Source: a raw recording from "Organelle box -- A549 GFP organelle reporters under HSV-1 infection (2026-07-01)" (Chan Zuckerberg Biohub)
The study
Live A549 human lung adenocarcinoma cells, each well carrying one GFP-tagged organelle marker, are left uninfected or given mCherry-tagged herpes simplex virus 1 (HSV-1) at MOI 3 and imaged on a spinning-disk confocal every 3 h.

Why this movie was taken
It is one of 16 fields from infected well B4; 9 fields of uninfected well A4 are the control. It was not chosen for what it shows, and fields of one well may overlap. Four panels show one field: top left, GFP-tagged ACTB (actin cytoskeleton), a maximum projection that may not span the cells' whole depth; top right, label-free phase, one plane; bottom left, the virus's mCherry, which fills infected cells, one plane; bottom right, Hoechst (DNA), one plane. Seven frames: 0, 3, 6, 9, 12, 15 and 18 h after virus was added. 0.351 µm per pixel. Fluorescence is reduced in size and shown at gamma 0.7 with fixed contrast; the brightest parts can saturate. Bleaching, drift and focus are uncorrected. Cells can move, divide or detach unseen between frames.

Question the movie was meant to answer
Over 18 h after virus is added, what happens, if anything, to the actin marker, cell shape, nuclei and viral mCherry signal, and when?

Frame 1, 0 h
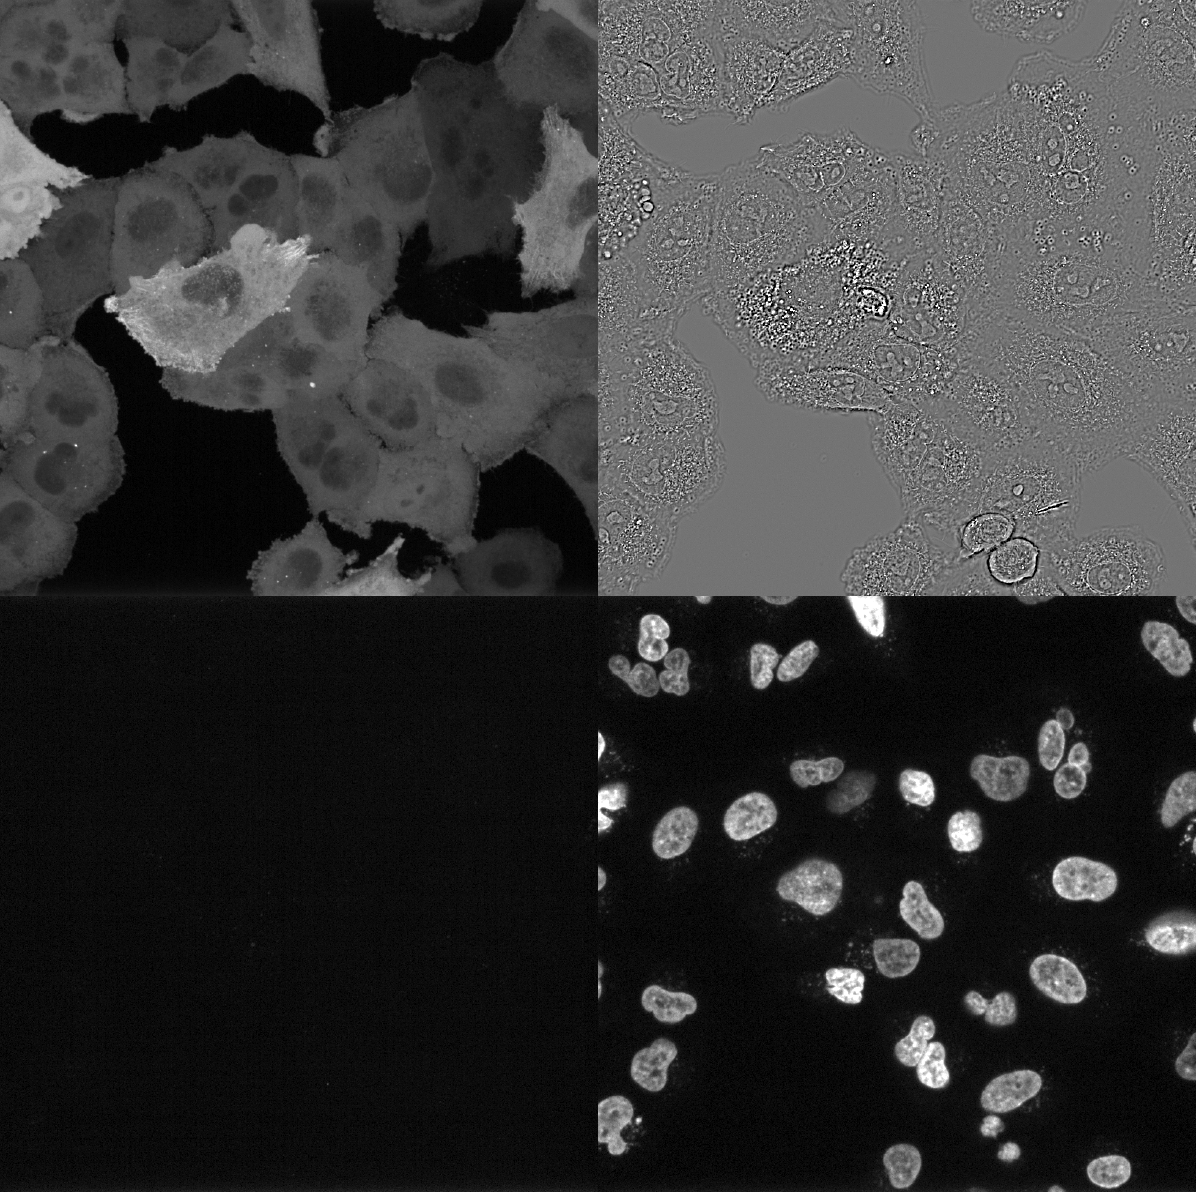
These A549 cells are lung epithelial cells that spread flat and hold together in islands, shaped by an actin network that turns over constantly between monomer and filament. GFP-ACTB reports both pools, so the diffuse cytoplasmic signal probably includes much unpolymerised actin, while brighter rims and fringes mark filament-rich edges. HSV-1 normally enters by membrane fusion, sends its capsid along microtubules to a nuclear pore, and transcribes and replicates its DNA in the nucleus. The experiment asks how that takeover reshapes actin, adhesion and nuclei, with mCherry reporting viral gene expression.

At 0 h the cells look essentially pre-infection. No cell has mCherry above background, as expected before the virus has had time to express its genes. Most are well spread, with ruffled or spiky free edges, close contacts with neighbours and nuclei that exclude most GFP-actin. A few cells are far brighter, probably through uneven expression of the tag; one is also densely granular in phase, so it may be stressed. Hoechst shows textured chromatin, but many nuclei are already lobed or fragmented-looking, so irregular shape alone cannot later be blamed on virus. Two rounded cells with small, compact nuclei may be dying or just divided; one frame cannot say which.

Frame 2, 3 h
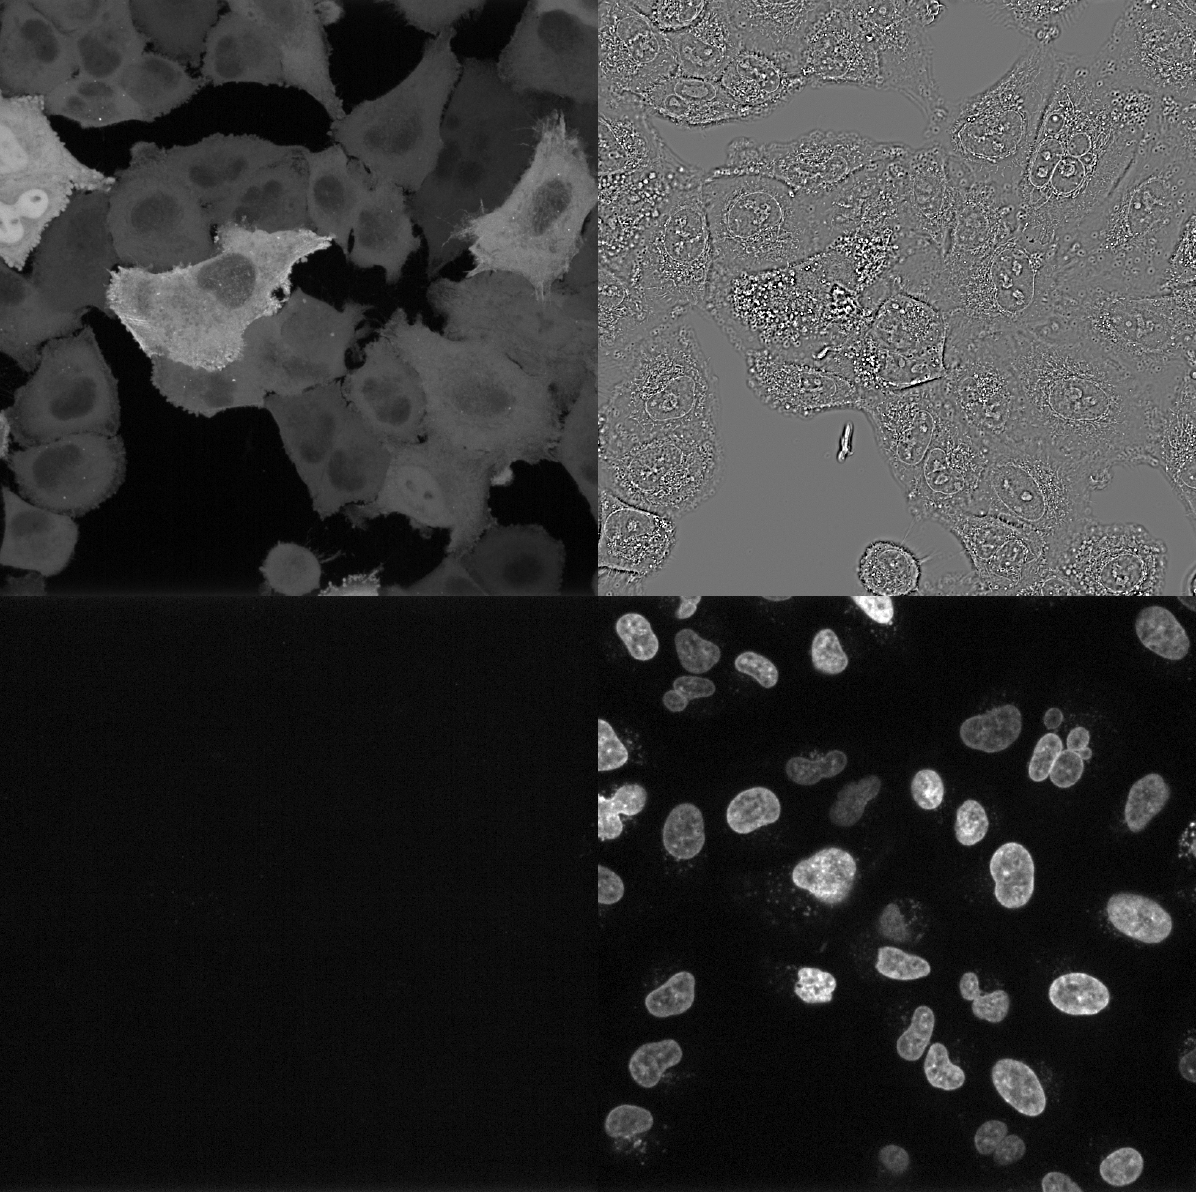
The cells are still remodelling actin and migrating much as uninfected epithelial cells do. Free edges stay ruffled or spiky, gaps within the island shift, and one cell at its upper edge has drawn into a tapered shape. mCherry remains at background. In other cells, HSV-1 immediate-early transcription is usually under way by 3 h, so viral genes may be active before enough reporter has accumulated and matured; this frame cannot show that.

The two rounded cells are gone. In their place, flatter cells carry a neighbouring pair of larger, less compact nuclei, favouring recent division over death. Nearby, a previously spread cell has rounded, leaving thin retraction fibres; its dim nucleus shows no obvious mitotic condensation and may have lifted partly out of plane. Early mitosis, stress or infection could explain this.

At least three cells, a touching pair at the field's edge and one low in the island, have nuclei brighter than cytoplasm in GFP-ACTB, exceptions to the usual exclusion. Uninfected fields contain such cells too, so this is a state of those cells rather than an effect of virus, perhaps altered nuclear actin transport. Most nuclei keep textured chromatin, without a shared infection-like change.

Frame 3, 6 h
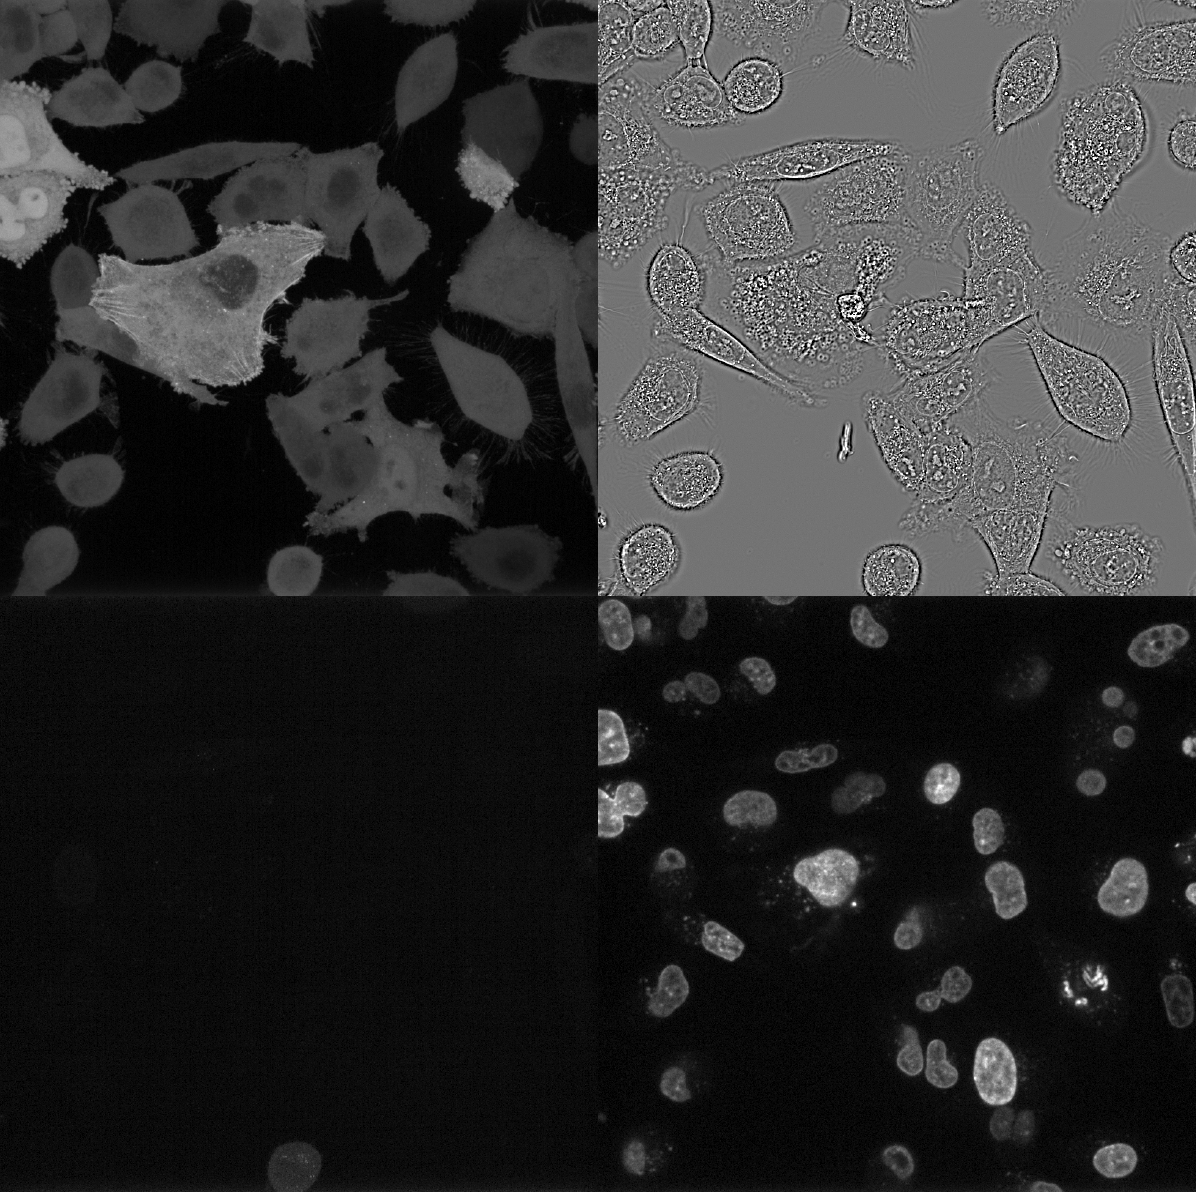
Infection is now undoing adhesion and spreading across much of the island. Neighbours have pulled apart, and many flat cells have become rounded or spindle-shaped, with fine retraction fibres where they were attached; cell cover has fallen from about 77% to 57% of the field in 3 h. Uninfected fields do the opposite, spreading from about 70% to about 90% cover over the same 6 h, so general culture stress is unlikely. The cell that rounded by 3 h is the first clearly mCherry-positive one, favouring infection over mitosis; another rounded cell is barely above background. Most retracting cells lack visible mCherry, so shape changes before enough reporter accumulates.

Actin is reorganised rather than simply lost: the brightest central cell stays spread and gains straight bundles near its edges, consistent with contractile stress fibres. Many retracted cells lose the nuclear shadow in GFP-ACTB, but their greater thickness in projection could hide it.

Chromatin in both rounded cells with mCherry forms a ring or crescent around a dim centre, perhaps displaced by a viral replication compartment. One spindle-shaped cell has scattered, condensed chromatin clumps, suggesting abnormal mitosis or virus-induced condensation. Many other nuclei remain textured.

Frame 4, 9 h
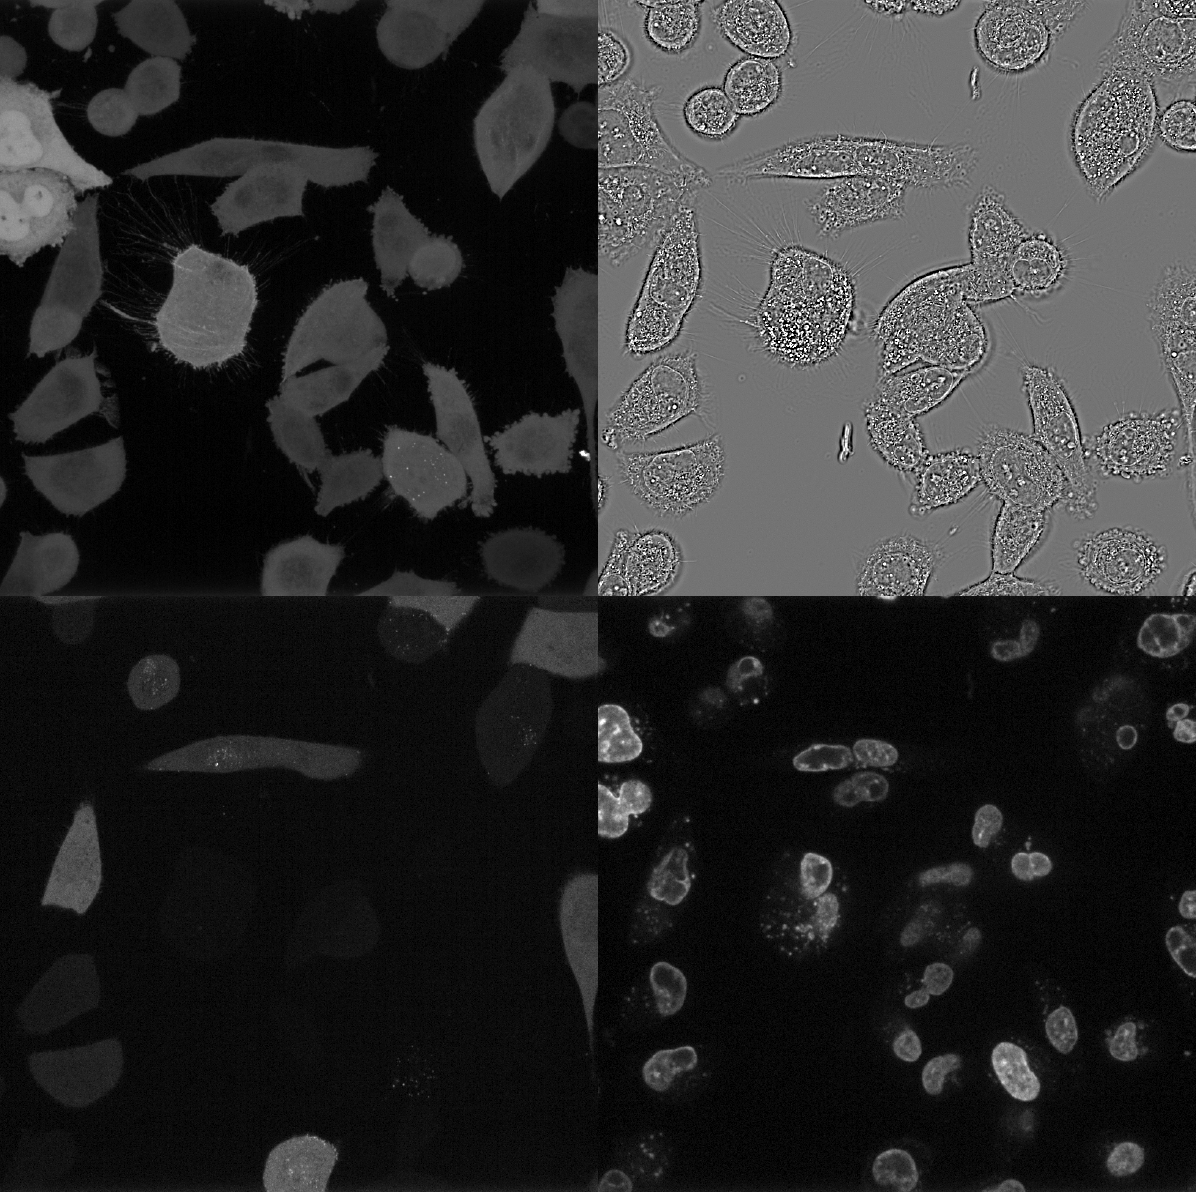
Viral gene expression has now spread through much of the island: about a dozen cells show mCherry at very different levels, so infection is advancing asynchronously. Ring-like chromatin around dim interiors is common and fits expanding replication compartments pushing host DNA toward the envelope.

Some neighbours have probably fused. At upper right, a small bright GFP-ACTB cell and a dim one, side by side at 6 h, are now one cell of uniform intermediate brightness, as mixing cytoplasm would give. HSV-1 gB, gD and gH/gL are enough to fuse cells (PMC10892784). The mCherry-positive spindle-shaped cell holds a hollow and a textured nucleus under one mCherry level where a separate neighbour lay, so it may have fused too.

The brightest central cell has shrunk from about 2,900 to 1,100 µm² and lost most of its edge bundles, leaving long retraction fibres; adhesion has probably failed under cortical contraction. Its cytoplasmic GFP-ACTB is about 30% lower and it now shows two nuclei, one hollowed, so fusion is possible here also. Its mCherry is barely above background, so remodelling preceded obvious reporter signal.

Rounding is not one-way: the first mCherry-positive cell has partly respread. The touching pair with GFP-bright nuclei remains spread and mCherry-negative. The third such cell has mCherry only in puncta matching GFP puncta, and textured chromatin; these could be autofluorescent vesicles.

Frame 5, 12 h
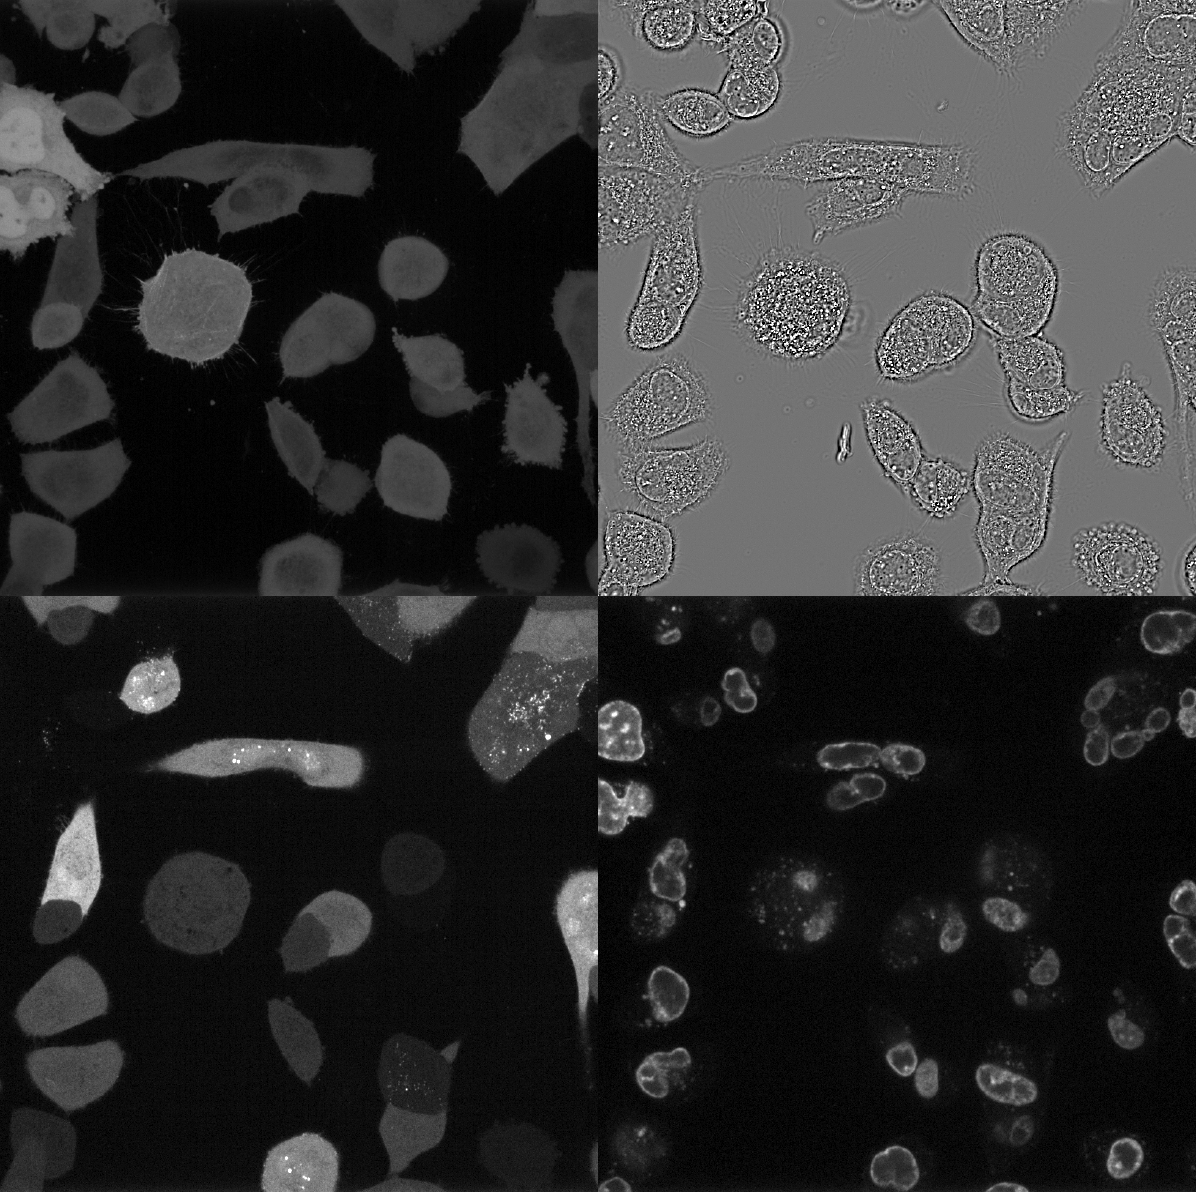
Viral protein production has risen steeply over these 3 h: cells already expressing mCherry are much brighter, and new ones have joined. The former brightest central cell has rounded into a near-circle with shorter retraction fibres but has stopped shrinking, at about 1,200 µm². Its mCherry is now unmistakable, so retraction preceded strong reporter expression. Several touching cells keep sharply different mCherry levels, so whatever fusion occurs is limited to some contacts.

Chromatin rims around dim interiors are more widespread, including in cells with little or no mCherry, consistent with nuclear change preceding the reporter. The cell that had only puncta at 9 h now has faint diffuse mCherry and hollowed chromatin, so it is probably infected, whatever the puncta are. Coarse puncta have grown elsewhere too, perhaps acid-stable mCherry collecting in lysosomes.

The probable fusion product at upper right has respread, bringing several small, hollowed nuclei or nuclear lobes into view. Its dim precursor already had four or five such lobes at 0–3 h, so most of these need not be new fragmentation. The touching pair with GFP-bright nuclei remains spread, without clear mCherry and with textured chromatin.

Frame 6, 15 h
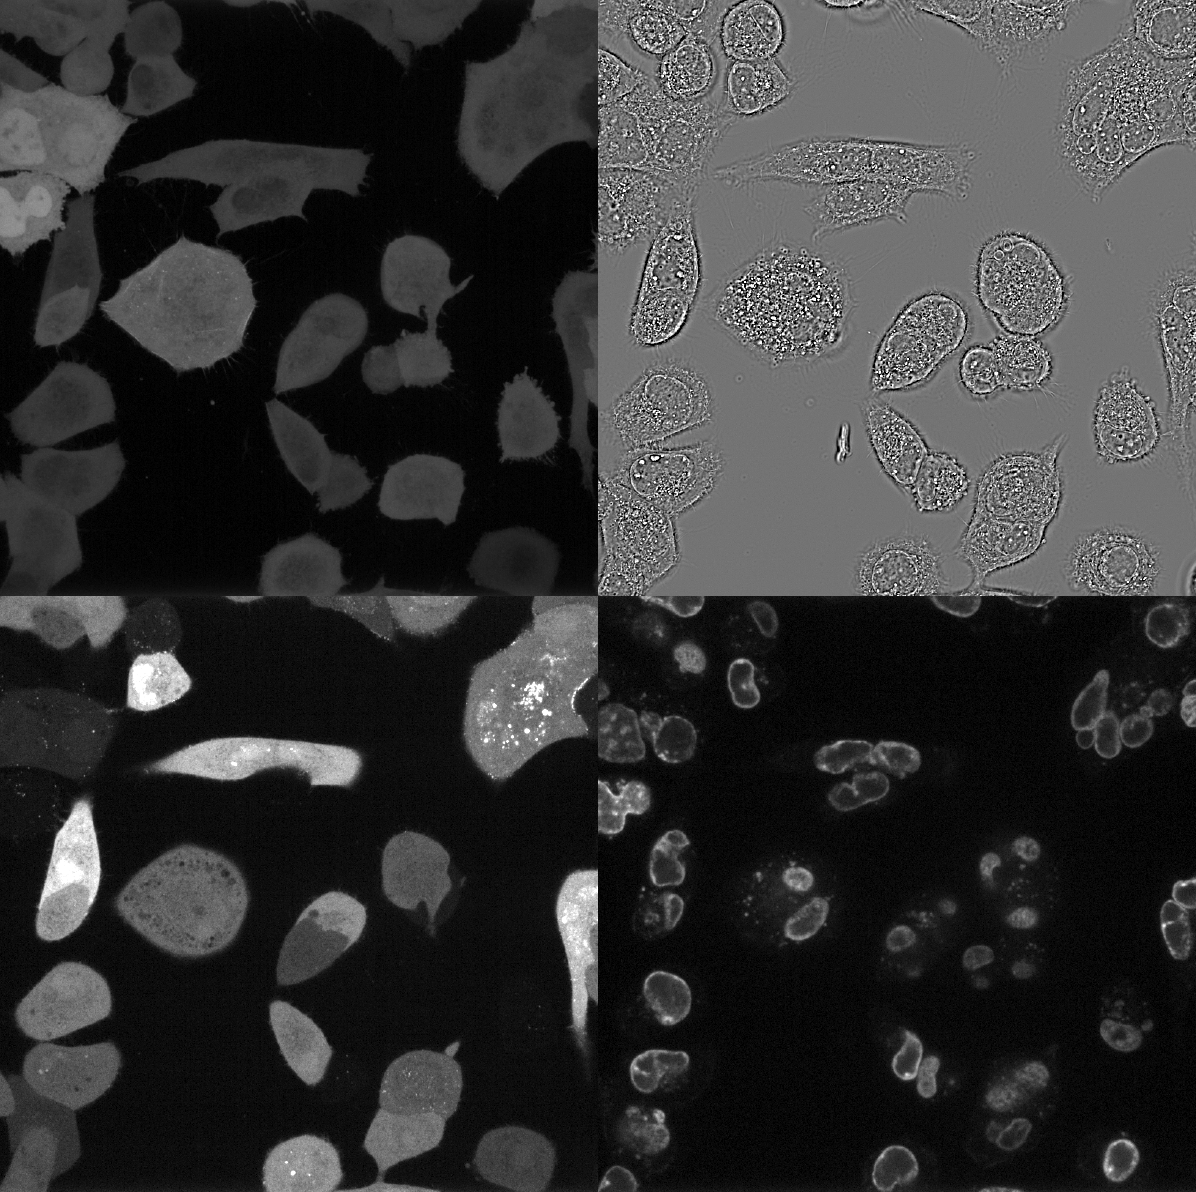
Viral protein continues to accumulate, while infected cells keep changing shape and some appear to fuse. The former brightest central cell has re-extended into a teardrop of about 1,600 µm². Its mCherry has risen and now outlines many peripheral vacuole-like spaces that exclude it, perhaps swollen endosomes or lipid droplets.

The upper cell of the pair with GFP-bright nuclei has most likely fused with an infected neighbour. It has spread and holds a hollow nucleus beside its own textured one, with faint mCherry throughout. Its cytoplasmic GFP-ACTB fell by about a third in 3 h while the lower cell's barely changed, which suits dilution better than bleaching or an overlapping cell. In the upper-right group the earlier mCherry boundary has gone and GFP-ACTB has drawn level across it, again favouring local fusion. How readily HSV-1 fuses cells varies with strain (PMC10675736). The central touching pair and others still differ sharply, so fusion is selective.

In two of the brightest cells, mCherry is strongest over the nucleus, suggesting nuclear entry or retention of the reporter. The lower cell of the GFP-bright pair is now faintly mCherry-positive. Several rounded or spiky cells still lack clear mCherry, so shape alone does not establish infection.

